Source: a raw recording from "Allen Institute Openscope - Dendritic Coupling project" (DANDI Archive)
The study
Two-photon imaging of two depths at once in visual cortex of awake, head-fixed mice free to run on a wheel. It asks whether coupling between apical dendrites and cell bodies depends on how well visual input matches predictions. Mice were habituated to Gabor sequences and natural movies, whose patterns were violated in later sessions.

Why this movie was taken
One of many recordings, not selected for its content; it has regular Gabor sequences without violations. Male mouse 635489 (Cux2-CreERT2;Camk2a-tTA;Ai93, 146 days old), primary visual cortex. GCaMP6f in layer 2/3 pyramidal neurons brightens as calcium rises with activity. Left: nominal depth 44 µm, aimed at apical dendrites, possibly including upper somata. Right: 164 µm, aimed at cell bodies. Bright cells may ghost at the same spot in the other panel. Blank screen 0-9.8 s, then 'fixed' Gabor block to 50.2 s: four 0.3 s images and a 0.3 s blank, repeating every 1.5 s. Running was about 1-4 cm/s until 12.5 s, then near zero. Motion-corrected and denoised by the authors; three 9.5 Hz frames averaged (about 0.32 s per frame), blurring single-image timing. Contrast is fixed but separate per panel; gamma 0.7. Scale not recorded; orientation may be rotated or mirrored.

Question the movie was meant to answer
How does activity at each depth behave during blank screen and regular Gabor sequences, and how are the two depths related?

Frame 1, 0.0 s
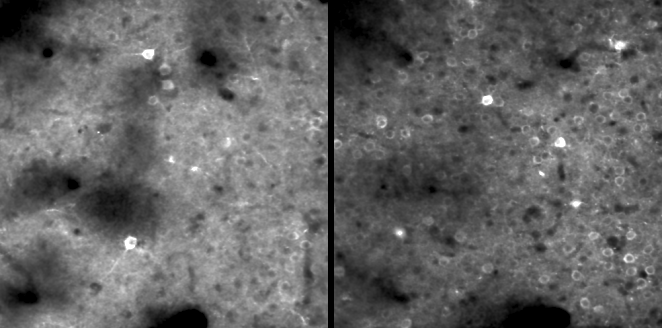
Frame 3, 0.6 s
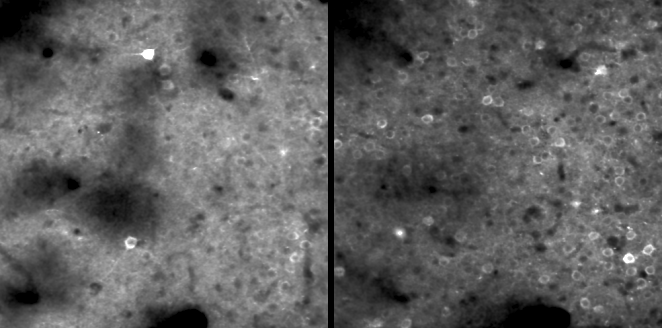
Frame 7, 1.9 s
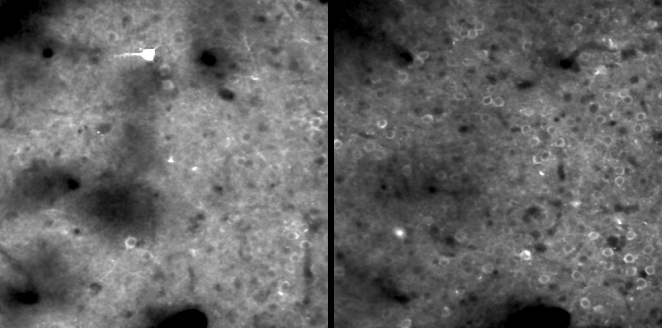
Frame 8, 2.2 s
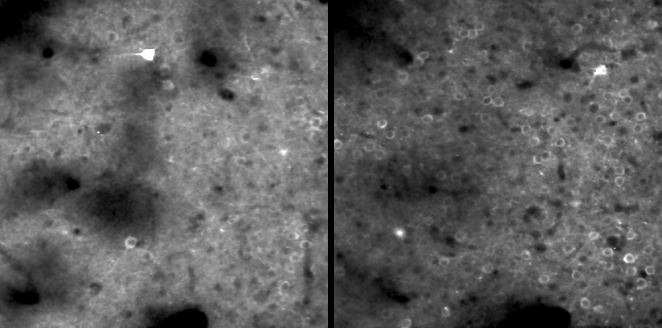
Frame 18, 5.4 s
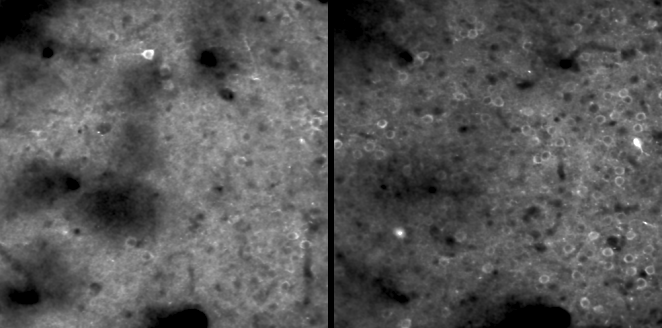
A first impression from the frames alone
A four-cell group fires together three times, with the same two cells leading in two of the episodes. Seen: the four are active at 0-0.6 s, 2.8 s and 46.4-47.0 s, with one pair ahead of the other by roughly 0.3-0.6 s in the first and last episodes. The group spans the blank screen and the Gabors, separated by more than 40 s. Established: co-active ensembles occur in spontaneous and evoked layer 2/3 activity. Inference: an ensemble with a preferred internal order. The movie starts during the first episode, so its true onsets are unseen, and the order at 2.8 s was not resolved.

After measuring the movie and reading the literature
Four cortical cells fire together; leaders not fixed
In one 50-second recording, four widely spaced neurons in a mouse's visual cortex lit up together three times, more often than chance in most tests, but the two said to lead did so clearly in only one of the two episodes whose start was filmed.

Four well-separated cell bodies in the deeper plane of mouse visual cortex brighten together at the start of this movie, near 3 s, and near 47 s. All four of four are above 30% of their own maximum in frames 2, 9-12 and 149-150, with peaks 5-17 times baseline. At a 50% threshold two of the three episodes remain.

The claimed internal order is not supported. Only two episodes have a visible onset. In the last, B and A rise one to two frames before D and C. In the second, D starts one frame before the others, and then all four rise sharply in the same frame. In the first, A and B are already fading when C and D peak, so their onset is unseen. Matching the leading pair in at least one of two further episodes has a chance of about 31%. The three-frame averaging blurs order within a frame, and B and D clip at their peaks.

Is the grouping more than chance? Mostly, but not in every test. Shifting each cell's activity over the clip gives three episodes with P=0.0002, and of all quadruples of 71 cells only this one has three (any such quadruple appears in at most 2% of surrogates). Shifts among running frames agree (P at most 0.003). Harsher tests weaken it: shifts confined to the short active bouts give P=0.005-0.21 depending on threshold, and a swap test that keeps population size makes some other quadruple in 4-53% of runs, although never these four as often as observed. The number of jointly active frames beats every shift surrogate. Members also fire outside the group, so two loosely linked pairs describe it better than a chain.

All three episodes fall in bins when the mouse was walking, but shifting the running record gives that overlap 15% of the time, and stronger running at 7.5-12.5 s drew none of the four. State drive therefore remains a rival, neither shown nor excluded. Image motion and duplicated frames were excluded; averaging, denoising or ghosting would not produce simultaneous rises in cells 86-212 pixels apart.

The group was not seen in two same-mouse movies 13-14 days later, though cell matching was weak, and no comparable quadruple appeared in four other movies at the same threshold.

Co-active layer 2/3 ensembles in spontaneous and evoked activity, and persistent sequences, are already reported in awake mouse visual cortex (PMC8376248). No ensemble analysis was seen in the record. What is seen is co-activity in one clip; its cause is untested. This is a small example of a known phenomenon.

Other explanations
1. Shared behavioural-state or sensory drive without a specific group. For: 3 of 3 episodes lie in the 6 of 20 non-zero running bins. Against: a circular shift of the running record gives that overlap with P=0.15, so it is not established; running at 7.5-12.5 s recruited none of the four; synchrony survives regression of population mean and shifts among running frames. Pupil, face and fine running data are not available. About 0.25.
2. Chance co-activity in busy periods plus selection by eye. For: bout-restricted and swap tests. Against: joint-frame counts beat all shift surrogates; best-of-all search P 0-0.02 for wider shifts. About 0.12.
3. Stereotyped ensemble led by A/B (first reader's inference). For: 1 clear episode, 1 compatible with unseen onset. Against: D starts first in episode 2; a chance match of the leading pair in at least one of two other episodes is about 0.31 (calculation: 1-(5/6)^2). About 0.06.
4. Gabor locking. Against: two episodes are in the blank, and 1 of about 27 cycles recruits all four. Under 0.01.
5. Motion, crosstalk, saturation or averaging. Against: checks. Three-frame averaging and denoising can blur onsets and so affect order within one frame, but cannot create joint rises in four distant cells. About 0.02.

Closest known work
PMC8376248 (opened), Pérez-Ortega et al., eLife 2021: co-active layer 2/3 ensembles in awake mouse visual cortex, spontaneous and evoked, tested against circular-shift surrogates; about 4.6 ensembles per 5-min session; fewer than half of neurons stay active across sessions; persistent temporal sequences found with seqNMF (Figure 4 - figure supplement 3, by caption). Same: layer, area, awake state, co-activity across spontaneous and evoked periods. Differs: many cells over minutes to weeks, against four cells, three events and 50 s here. Left as new: only that the starting cell differed between two episodes of one group, which is too little to claim as a finding.
PMC10860604 (opened by word search only): soma and apical dendrite responses to pattern violations; no matching passage.
PMC9197391 (not opened; abstract): ensemble formation in layer 2/3 slices.
PMC11015011 (not opened; abstract): visually driven ensembles in awake mouse visual cortex.
PMC9925052 (not opened; abstract): single spikes trigger repeatable sequences in a model of turtle cortex.
PMC5030095, PMC6562203 (not opened; abstracts): locomotion and state modulate mouse V1.

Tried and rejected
Fixed leader pair: not supported, D starts a frame early in episode 2. Stimulus locking: rejected. Global fluctuation: not sufficient. Walking as the gate: my own earlier reading, weakened because the overlap has P=0.15 under shifts of the running record, and running at 7.5-12.5 s drew none of the four. Motion or duplicated frames: rejected. Recurrence in the same mouse 13-14 days later: not found, weak test. Loose-threshold quadruples in other movies: one in rec_15984182 not matched by 40 surrogates but absent at higher thresholds; nine in rec_15984712 matched by 15% of surrogates. Not runnable: full-session lag order, deconvolution at native rate, stimulation of the leading pair, pupil or face covariates.

